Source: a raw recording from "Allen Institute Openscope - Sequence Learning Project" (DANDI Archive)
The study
Head-fixed mice passively watch three 2 s natural movie clips (A, B, C) while two-photon microscopy images four visual cortical areas at two depths each. The collection was made to ask whether cortical neurons come to predict a learned sequence, and whether this is common to several areas.

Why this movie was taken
One of many recordings, not chosen for its content. Awake male mouse 683238 (Cux2-CreERT2;Camk2a-tTA;Ai93), one earlier A-B-C training session on record; posteromedial visual cortex (PM), 161 µm deep. GCaMP6f in upper-layer excitatory neurons brightens when a cell fires. Left: fluorescence, fixed contrast. Right: same field as dF/F over each pixel's clip median, 0% black to +32% white, extra smoothing; flickering speckle is noise. The excerpt is 59.32 s, 58 min into the session, in the random-order block after 500 A-B-C repeats. Frames average 4 raw frames, about 0.42 s apart; 1.19 µm per pixel. Onsets (s): A 4.8, 6.8, 8.8, 12.8, 18.8, 36.8, 38.8, 40.8, 50.8; B 0.8, 10.8, 16.8, 24.8, 28.8, 30.8, 54.8; C -1.2, 14.8, 20.8, 22.8, 26.8, 34.8, 44.8, 56.8; grey 2.8, 32.8, 42.8, 46.8, 48.8, 52.8, 58.8. Running speed 0 throughout. Single plane, motion-corrected, cropped, shrunk; orientation uncertain.

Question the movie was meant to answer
Does activity in this field change over the clip, where and when, and does it bear any relation to the clips or grey screen?

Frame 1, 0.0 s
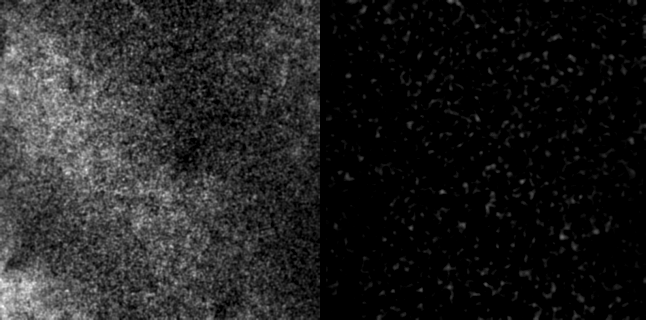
This field holds layer 2/3 excitatory neurons of PM, a higher visual area that receives input from primary visual cortex and thalamus, and the surrounding neuropil of dendrites and axons. When a cell spikes, calcium enters through voltage-gated channels, binds GCaMP6f and brightens it within tens to hundreds of milliseconds; extrusion and buffering then dim it over roughly a second, so single bursts should span only a few of these frames. In mouse visual cortex generally, upper-layer cells fire sparsely and each prefers particular image features. After 500 ordered A-B-C repeats, the clips now come in random order, so a response could reflect the clip itself, a violated expectation, or neither.

Clip C has been on for about 1.2 s and the mouse is stationary. The population looks quiet: dF/F shows only scattered specks smaller than a soma, with no cell-sized event or field-wide rise. Resting fluorescence is diffuse, as expected of labelled neuropil, and few if any somata can be resolved. It is stronger in a broad oblique band and one corner; the darker zones between are probably shaded by overlying vessels or less densely labelled, not silenced. Weak signal means that modest firing could be missed.

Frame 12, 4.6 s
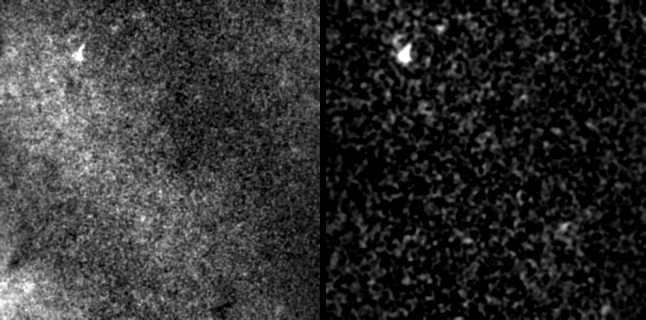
The field moves from near silence to sparse firing by single cells, with no wave passing between them. At 0.4 s, late in clip C, a soma-sized cell near the edge of the darker tissue fires for one frame. In clip B, by 2.1 s, 1.3 s after onset, two soma-sized cells brighten: one at the outer edge of the bright band, one in the darker tissue opposite. The second is fading by 2.5 s and both have nearly gone by 2.9 s. That suits brief bursts cleared by GCaMP6f's fast decay. Features in C and B could drive these cells, but one presentation of each cannot show this.

A different cell, beside the bright band, then fires during the grey screen. It is detectable at 3.8 s, a second after grey onset, and stronger still at 4.6 s, just before clip A. Renewed growth implies further spikes, since one burst would already be dimming. Its tapered outline suggests a pyramidal soma with the base of a dendrite. It might reflect an offset response, spontaneous firing or anticipation. Such cells were probably invisible earlier because GCaMP6f is dim at resting calcium.

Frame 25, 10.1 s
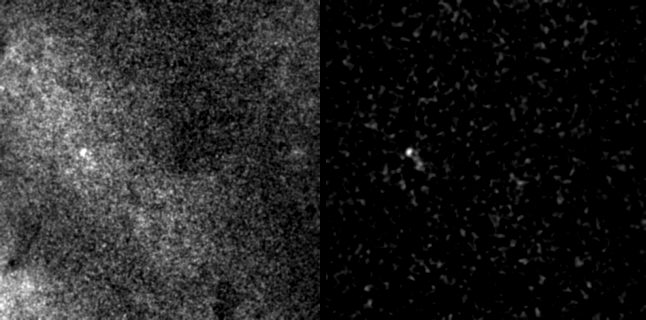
Clip A starts to show a repeated response, with particular cells or processes active within its first second. A diffuse patch high in the bright band appears 0.2 s into the first A, peaks at 5.5 s and returns at 9.3 s, 0.5 s into the third; only a point beside it is clear in the second. A soma-sized source lower in the band, at most a trace at 5.5 s, fires at 7.6 and 9.7 s, 0.8 and 0.9 s into the second and third A. Each time it is gone within a frame, as expected of a short burst followed by calcium clearance. Two similar delays at one site make a feature of early A the simplest drive, though chance remains possible. A source across the field is also active at 5.5 and 9.7 s.

The grey-period cell is still bright at 5.0 s, just after A begins, and only a residue at 5.5 s, so its burst ended around A onset and calcium was cleared.

An elongated source between these sites also brightens at 7.6 s and a neighbouring point at 10.1 s. These could be dendrites, soma caps or separate cells, and neither keeps a fixed delay in A.

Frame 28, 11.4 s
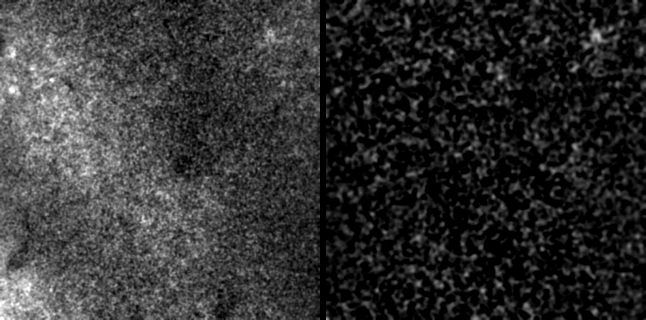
Activity passes between single cells across the switch from clip A to clip B. The point seen at 10.1 s is gone by 10.5 s, when a soma-sized source with tapered edges, probably a pyramidal cell, appears in the darker tissue. It is dimmer and rounder at 10.9 s and lost in the background by 11.4 s, as expected of a short burst followed by calcium clearance. It began before B's onset at 10.8 s, so B cannot have triggered it; a late feature of A or spontaneous firing could have.

Two neighbouring sources near the far edge, about 16 µm apart, brighten by 10.9 s. One is gone by 11.4 s while the other is stronger, so they are probably two cells, or parts of one that clear calcium at different rates. So soon after the switch, their firing may belong to the end of A or the start of B.

The whole field's dF/F is raised at 11.4 s, 0.6 s into B. Raw fluorescence has been rising near clip onsets before, at 4.6 to 5.0, 6.7 and 8.8 s, which ties it to the stimulus. Neuropil input is one explanation; light from the screen reaching the detector is another.

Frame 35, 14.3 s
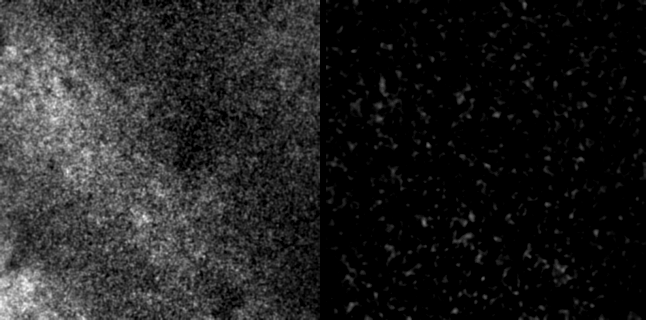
Cells that fired in earlier presentations of B and A now fire again at similar delays, so both clips seem to drive particular neurons. At 12.2 s, 1.4 s into B, the darker-tissue neuron that fired 1.3 s into the previous B is strong, and it is only a trace by 12.6 s. A second source, at the edge of the bright band, follows at 12.6 s, 1.8 s into B; it was also active at 2.5 s, at the same delay.

At 13.5 s, 0.7 s into the fourth A, the soma-sized cell lower in the bright band fires strongly, as it did 0.8 and 0.9 s into the second and third A. It is weaker by 13.9 s and gone by 14.3 s, fitting a short burst followed by calcium clearance. The patch high in the band rises with it, and so does the source across the field, which lasts to 13.9 s. Input shared by these cells from an early-A feature is now the simplest explanation.

Field-wide dF/F rises briefly as A begins (13.0 s), then falls to a low at 14.3 s, mid-clip. This follows the clip, but does not show suppression of firing, since local bursts occur during the fall.

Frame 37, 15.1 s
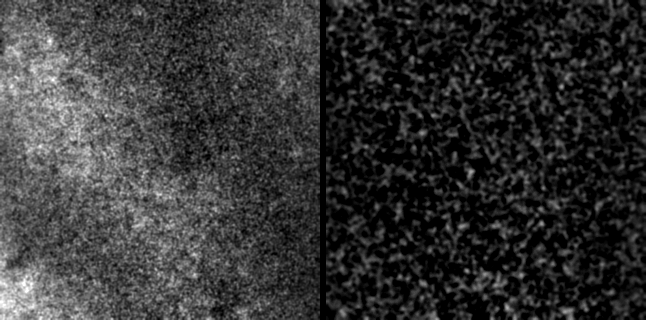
A single neuron fires a brief burst at the end of clip A, and field-wide brightness then rises as clip C begins. At 14.7 s, about 1.9 s into A, a rounded, soma-sized source brightens in the darker tissue, also visible in raw fluorescence. It was not detectable at 14.3 s, so its calcium rose within one sampling interval. By 15.1 s it is a trace, a fast decline that suits a few spikes followed by calcium clearance. Since it began before C, the burst is better explained by a late feature of A or by spontaneous firing. It is a different cell from the one that fired late in the third A.

Field-wide dF/F recovers from its low at 14.3 s, partly by 14.7 s and further by 15.1 s, 0.3 s into C. Clip A also ended with a recovery before its earlier repeats, so the early start belongs to A's own time course. The rise is spread evenly rather than confined to labelled cells, so screen light reaching the detector fits it at least as well as new input to the neuropil. No cell clearly responds to C yet.

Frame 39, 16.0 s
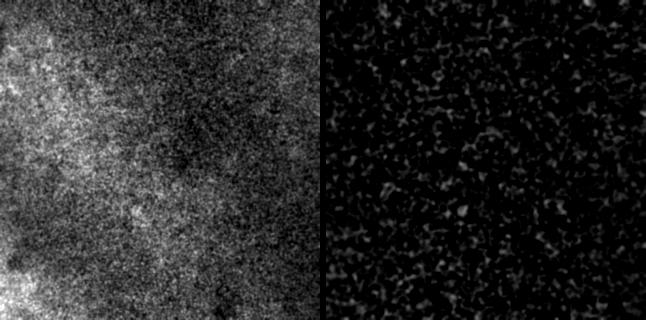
Two sources fire during early clip C, while field-wide brightness falls. At 15.6 s, 0.8 s after C's onset, a compact point in the lower bright band lights up at a site that was not distinct at 15.1 s, and it shows in raw fluorescence too. By 16.0 s it is dimmer, as expected of a short burst being cleared. Since it began after C started, it is a candidate response to C, though spontaneous firing remains possible.

A second source, nearer the lower edge, also rises at 15.6 s and is lost by 16.0 s. Its diffuse outline would suit a cell partly out of the focal plane, or dendrites or axons. It is a second early-C candidate, with the same caution.

Field-wide dF/F declines through both frames, so the rise around C's onset was not sustained. Such short rises after clip changes have recurred, which points to the stimulus, either through brief neuropil input or through screen light reaching the detector. The two local bursts stand out against this fall, so the even background cannot account for them.

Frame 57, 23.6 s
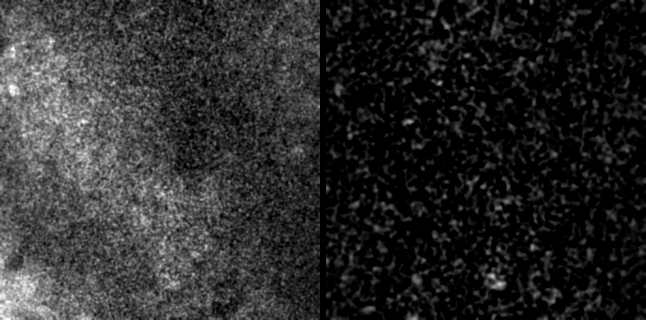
Individual neurons now repeat at set times in a clip, the clearest sign so far of clip-driven firing. The darker-tissue neuron is active in B again, from 17.7 s with its peak at 18.1 s, 1.3 s after onset, as in both earlier B clips. It is still faintly active at 18.5 s, when the late-B source joins it, 1.7 s in. It also fires at 21.0 s, 0.2 s after A gave way to C, so its firing is not exclusive to B.

In C, the lower source fires at 21.5 s, 0.7 s in, and at 23.1 to 23.6 s, 0.3 to 0.8 s into the next. A small cell near the edge of the darker tissue fires late instead: at 16.4 s, then at 22.3 to 22.7 s, 1.5 to 1.9 s into C. It was also active at 0.4 s, at the same phase, so C seems to drive different cells in turn.

The cell at the outer edge of the bright band is active from 17.2 to 18.5 s, through B, and again at 22.3 s, late in C. B or several features may drive it.

Field-wide dF/F is again raised soon after clip onsets (17.2, 21.0, 23.1 s).

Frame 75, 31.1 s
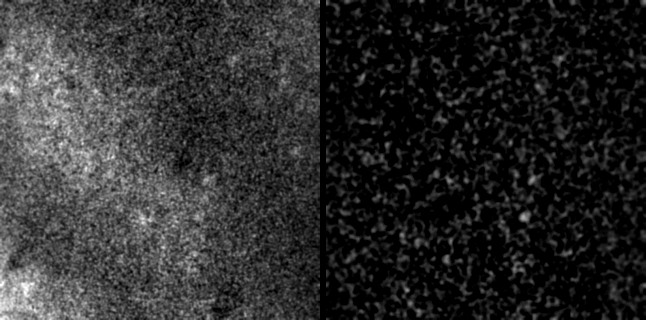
Clip-related firing becomes reliable, because several neurons repeat their earlier timing. The darker-tissue neuron is strong at 26.1 s and again from 29.9 to 30.3 s, 1.3 to 1.5 s into B at its peaks. With the events at 2.1, 12.2 and 18.1 s it has fired in all five B clips, so a mid-B feature almost certainly drives it. The late-B source follows it both times, at 26.5 and 30.3 to 30.7 s.

Clip C recruits its own cells. The lower source, quiet during B, fires at 27.3 s, 0.5 s in, as in earlier C clips, and a companion at the lower edge fires with it. The late-C cell fires at 24.4 and 28.6 s, 1.6 and 1.8 s in, when the early-C sources are quiet. Similar serial firing is known from recordings in AM and PM, where most neurons are active in particular segments of a movie [PMC10619982].

The cell at the band's outer edge is bright from 26.5 s, late in B, to 28.2 s in C, then again in mid-B (30.3 s). It seems broadly tuned.

Field-wide dF/F is raised in mid-B and low around the ends of C, a time course that repeats with each clip.

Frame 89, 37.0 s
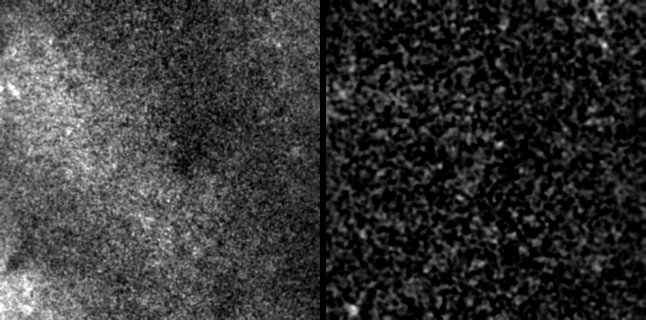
Neurons now fire in succession while the screen is grey, so strong bursts do not need an ongoing clip. First, the B-preferring neuron brightens again, from 31.6 s, 0.8 s into B, and then fades slowly to 32.8 s; this time it is weaker, soon after its previous burst.

By 33.2 s, 0.4 s into grey, the two neighbouring sources near the far edge fire, with the outer one lasting to 34.5 s. They were also active in the same order around the A-to-B switch. Late-B input, an offset response or spontaneous firing could drive them.

The cell beside the bright band that fired in the first grey period is active again at the same site, from 33.7 to 34.9 s, starting 0.9 s into grey compared with 1.0 s before. Both grey screens followed B, so a delayed offset response is plausible, though two events are few.

Clip C then recruits its usual cells: the source at the lower edge at 35.3 s, with the lower one weaker, and the late-C cell at 36.6 s, 1.8 s in. Field-wide dF/F climbs gradually in grey, falls late in C and jumps 0.2 s into A.

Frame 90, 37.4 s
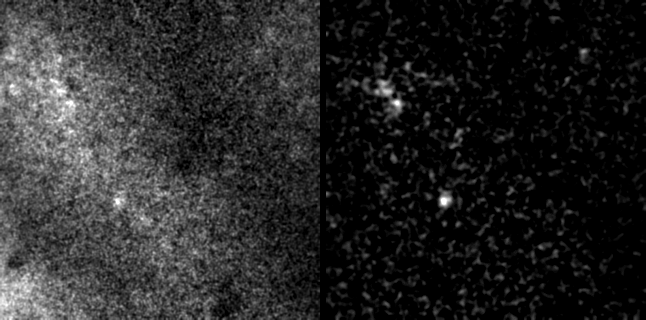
Early in clip A, the cells and processes that responded in earlier A clips become active together again. By 37.4 s, 0.6 s after onset, the soma-sized source lower in the bright band is strong, and a point and a broader patch brighten higher in the band. A weaker source rises across the field. None was distinct at 37.0 s, so their calcium rose within one sampling interval, suggesting short, nearly simultaneous bursts. The lower source, also visible in raw fluorescence, is probably a soma; the patch is more likely dendrites and axons, or several cells close together.

The same lower site fired 0.7 to 0.9 s into A at 7.6, 9.7 and 13.5 s, and the patch was active at 5.5, 9.3, 13.5 and 19.4 s. Input evoked by an early-A feature explains this better than chance firing. The response has survived 16 s without an A clip, so it does not depend on an immediate repeat.

Field-wide dF/F falls as these sites brighten, so a uniform rise cannot explain them, and the tissue keeps its position and texture between the two frames, so movement is not needed either.

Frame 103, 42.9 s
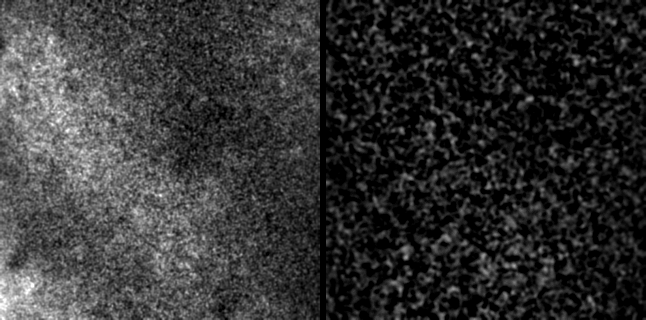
The early-A response recurs in both further A clips, so a feature of A almost certainly drives it. The patch high in the bright band fades to a residue by 38.3 s, returns at 39.5 s, 0.7 s into the second A, and again at 41.2 s, 0.4 s into the third. The soma-sized lower source stays bright at 37.9 s, returns weakly at 39.5 s, and at 41.6 s, 0.8 s in, gives its strongest burst yet. The source across the field also fires at 37.9, 39.5 and 41.6 s. In the third A the patch leads by one frame, so the sites may respond to successive features. All have faded by 42.5 s, as expected of brief bursts followed by calcium clearance.

A small source near the far edge is active 0.3 s into the second A and 0.0 to 0.4 s into the third, as it was 0.2 s into the first. It was not clear in the earlier A clips, so it remains a weaker candidate.

Field-wide dF/F is raised at 42.9 s, only 0.1 s into grey. That is very early for a cortical offset response, so screen light reaching the detector is a likelier source.

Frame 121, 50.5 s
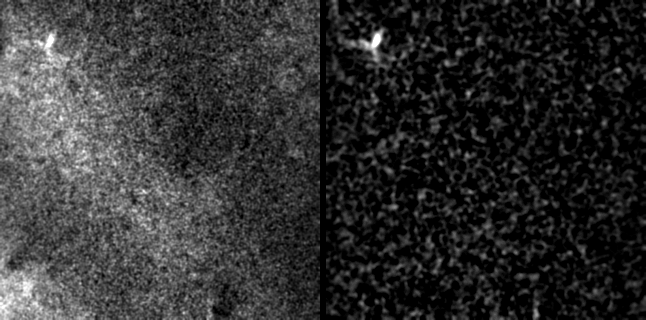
Grey screens leave the population firing, and one branched cell becomes active in grey repeatedly. At the upper end of the bright band it fires at 43.3 to 43.8 s, 0.5 s after A gave way to grey, at 48.4 to 48.8 s, and very brightly at 50.5 s, after two silent frames. Its branches suggest a pyramidal soma with proximal dendrites. The varied delays argue against a fixed offset response; disinhibition in the absence of a clip or spontaneous firing is simpler.

The strongest burst so far comes from a soma-sized cell in the darker tissue. It begins at 44.2 s, peaks at 44.6 s, 1.8 s into grey, and decays into C. It fired late in A at 10.5 s, so A is not required.

Clip C again recruits its cells in order: the lower source and its lower-edge companion at 45.4 s, 0.6 s in, then the late-C cell at 46.3 to 46.7 s, 1.5 to 1.9 s in. The late-C cell has now fired in six of six C clips seen in full. The lower source also fires at 47.5 s, 0.7 s into grey, and separate small sources at 47.1 and 48.0 s.

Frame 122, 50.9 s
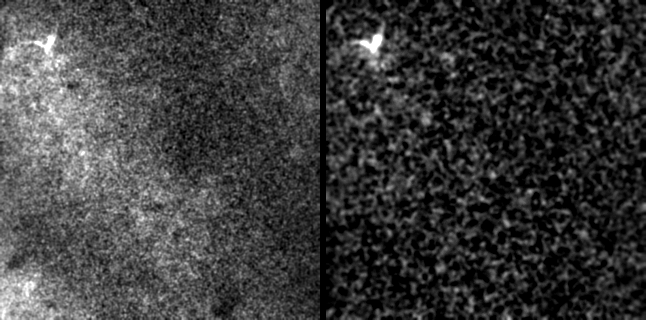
A single neuron keeps firing through the end of grey, and its calcium signal now fills more of its branches. At 50.5 s GCaMP6f was strongest in one elongated part; by 50.9 s the junction and side arm are also very bright, in raw fluorescence too, forming a sharp V. The side arm and junction gain signal while the first arm has already dimmed slightly. Further spikes probably added calcium, perhaps carried into the dendrites by back-propagating action potentials. A had been on for only about 0.1 s and the rise predates it, so A did not start this burst.

The V of two similar arms makes a soma with dendrites a less secure reading; a branching dendrite of a cell at another depth fits as well. The same V was visible at 43.3 s, so this is one structure firing repeatedly.

A diffuse haze beside the cell is probably out-of-focus parts of it, or nearby neuropil. Field-wide dF/F is at its highest so far, as A begins, while the tissue keeps its position and texture. So prompt and even a rise fits screen light better than neuropil input or movement. No early-A response is distinct yet.

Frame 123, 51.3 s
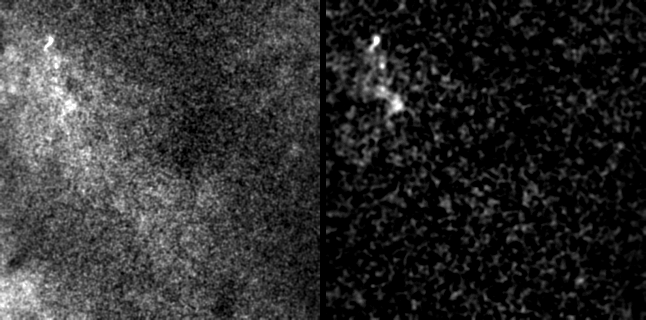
Early in clip A, the response high in the bright band appears again as the grey-period burst wanes. By 51.3 s, 0.5 s into A, a small point and a broader patch with a bright core light up below the V-shaped cell; neither was distinct at 50.9 s, and the patch shows in raw fluorescence too. Their site and delay match those at 37.4 and 41.2 s, and the patch has now been detected in eight of nine A clips, though often weakly. Input driven by an early-A feature probably reaches a group of cells, dendrites or axons here. The soma-sized lower source, the other regular responder, is only beginning to rise, which fits its usual delay of 0.6 to 0.9 s.

The V-shaped cell loses most of its side arm, about five sixths of its brightness, while the junction loses only about a third and one arm stays bright with a short tail. Since the tissue does not visibly shift, calcium clearance is the simpler cause: thin dendrites, with more membrane per volume, should clear it faster. Field-wide dF/F falls as the patch rises, so the patch is a local change.

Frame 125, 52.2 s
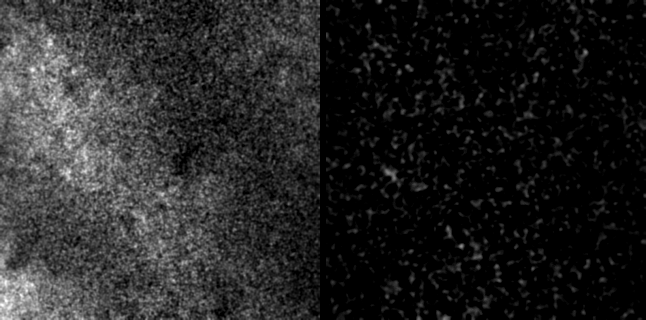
The early-A activity proves brief and staggered, and the population then falls quiet midway through the clip. By 51.7 s, 0.9 s into A, the patch high in the bright band is only a faint trace and the V-shaped cell a weak residue; both are lost by 52.2 s. Short bursts followed by calcium clearance explain this, and the earlier early-A responses also ended quickly.

As the patch fades, two other members of the early-A group brighten at 51.7 s. One is the soma-sized cell lower in the band, now with a faint process; the other is the diffuse source across the field. Both fired 0.6 to 1.1 s into most earlier A clips. The lower cell's burst is modest, and it has now been clear in seven of nine A clips, so its response is reliable in time but variable in strength. The patch leads and these follow, as at 41.2 and 41.6 s.

Both fade by 52.2 s, when only a weak source at the band's edge stands out. Field-wide dF/F is low at 52.2 s with A still playing, as it was in the middle of earlier A clips.

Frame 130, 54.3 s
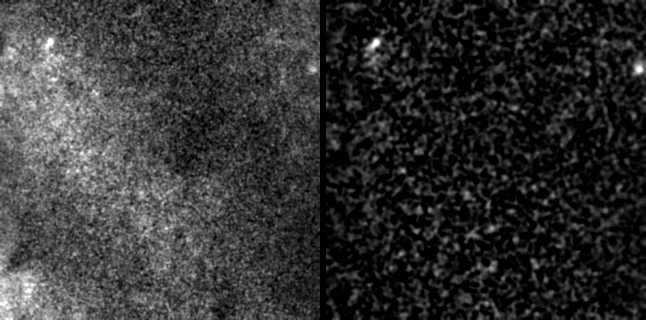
The V-shaped cell fires again in grey. It is faint at 53.0 s, but by 53.4 s, 0.6 s after A ended, both arms are very bright, in raw fluorescence too. It also fired 0.5 s after the previous switch from A to grey, at 43.3 s, so an offset response to A is plausible. Other bursts came deep into grey, however, so grey firing is not always tied to an offset. The thin side arm is lost by 53.8 s while the junction still shines, dimmer, at 54.3 s. The same order occurred at 51.3 s, which supports faster calcium clearance in thin processes. The haze beneath also returns, probably out-of-focus parts of the cell or nearby neuropil.

Before this, a soma-sized cell in the darker tissue fires very strongly at 52.6 s, 1.8 s into A, fades by 53.0 s and is gone by 53.4 s. The same cell fired 1.7 s into A at 10.5 s, but also 1.8 s into grey at 44.6 s, and not clearly in most other A clips. Late-A tuning is therefore doubtful.

Another cell or process at the far edge brightens at 54.3 s, while field-wide dF/F rises slowly during grey.

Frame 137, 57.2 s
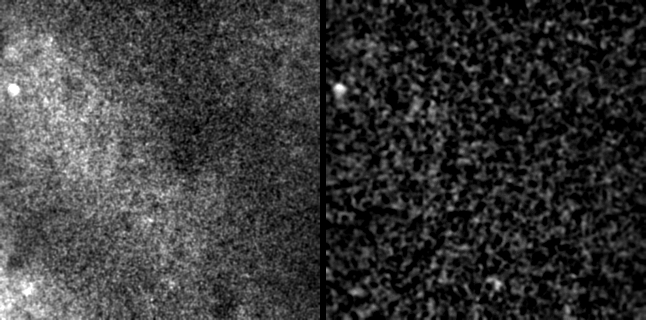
The B-preferring neuron in the darker tissue fires through much of clip B. It is visible at 55.1 s, 0.3 s after onset, bright by 55.5 s, peaks at 56.0 s and is still strong at 56.4 s, then dims at 56.8 s and is gone by 57.2 s, as C begins. GCaMP6f stays high for longer than a short burst would allow, so spiking probably continued. This is the same cell as before, and it has now fired in all seven B clips. Its peak 1.2 s after onset is close to the usual delay, although it starts earlier here.

The cell at the band's outer edge also rises during B, by 55.5 s, and stays bright through 56.8 s and 0.4 s into C. Its local signal is nearly steady, so an apparent dip at 56.8 s follows the field-wide brightness rather than a pause in firing. It has been active in most B clips and in several C clips, which suggests tuning to features of both.

The early-C source and its companion at the lower edge appear at 57.2 s, in their usual place. The V-shaped cell is down to a faint haze by 54.7 s, before B, so its burst ended without a clip change.

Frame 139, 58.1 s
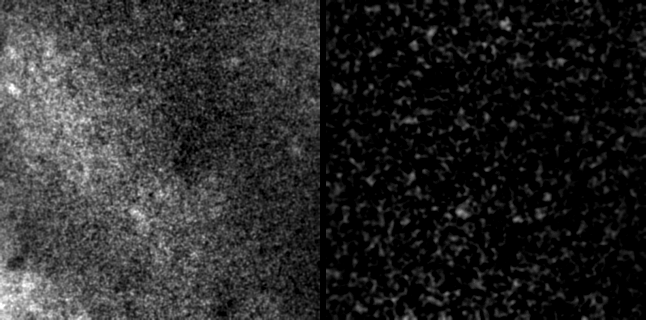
Clip C ends its early phase with brief bursts, and activity then passes to other cells while C is still playing. By 57.6 s, 0.8 s into C, a compact cell in the bright band lights up strongly, in raw fluorescence too. It was not distinct at 57.2 s and is only a weak residue by 58.1 s. Its delay matches the burst at 15.6 s, but that one lay lower in the band, so this is a different cell, and it was not clearly active in other C clips.

The lower source is weaker at 57.6 s and gone by 58.1 s. It has now fired 0.3 to 0.8 s into all seven C clips seen from their start, so an early-C feature almost certainly drives it. The cell at the band's outer edge stays bright through 57.6 s, then dims to a trace.

By 58.1 s the site lower in the band that fired at 15.6 s brightens again, 1.3 s into C rather than 0.8 s. The late-C cell near the edge of the darker tissue also begins to rise. Field-wide dF/F falls over the same frames, as it usually does in C, without any visible shift of the tissue.

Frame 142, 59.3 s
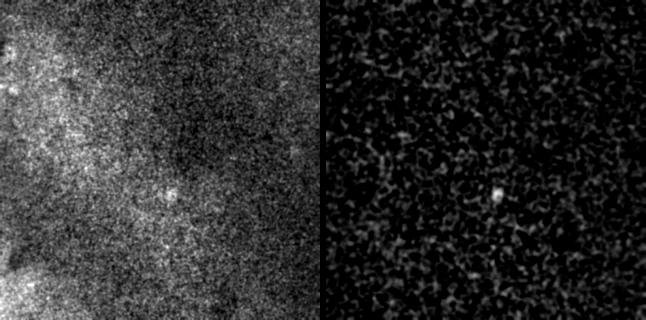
The field ends as it ran throughout, with single neurons firing in turn. The late-C cell near the edge of the darker tissue peaks at 58.5 s, 1.7 s into C, also in raw fluorescence. It is dimmer at 58.9 s and lost by 59.3 s, as expected of a short burst followed by calcium clearance. It has now fired 1.5 to 1.9 s into all seven C clips, and was active at that phase of the one under way at the start, so a late feature of C almost certainly drives it. This is its strongest burst yet, so its timing is steadier than its strength.

By 59.3 s, 0.5 s into grey, a compact source at the lower end of the bright band fires, having been only a trace at 58.9 s. An offset response or spontaneous firing could explain it, since this site was not clearly active before.

Over the whole excerpt, activity clearly changes, and each clip drives its own small set of cells at repeated delays: early A, mid and late B, early and late C. Grey-period bursts show that firing can also occur without a clip. Expectation effects remain untested.

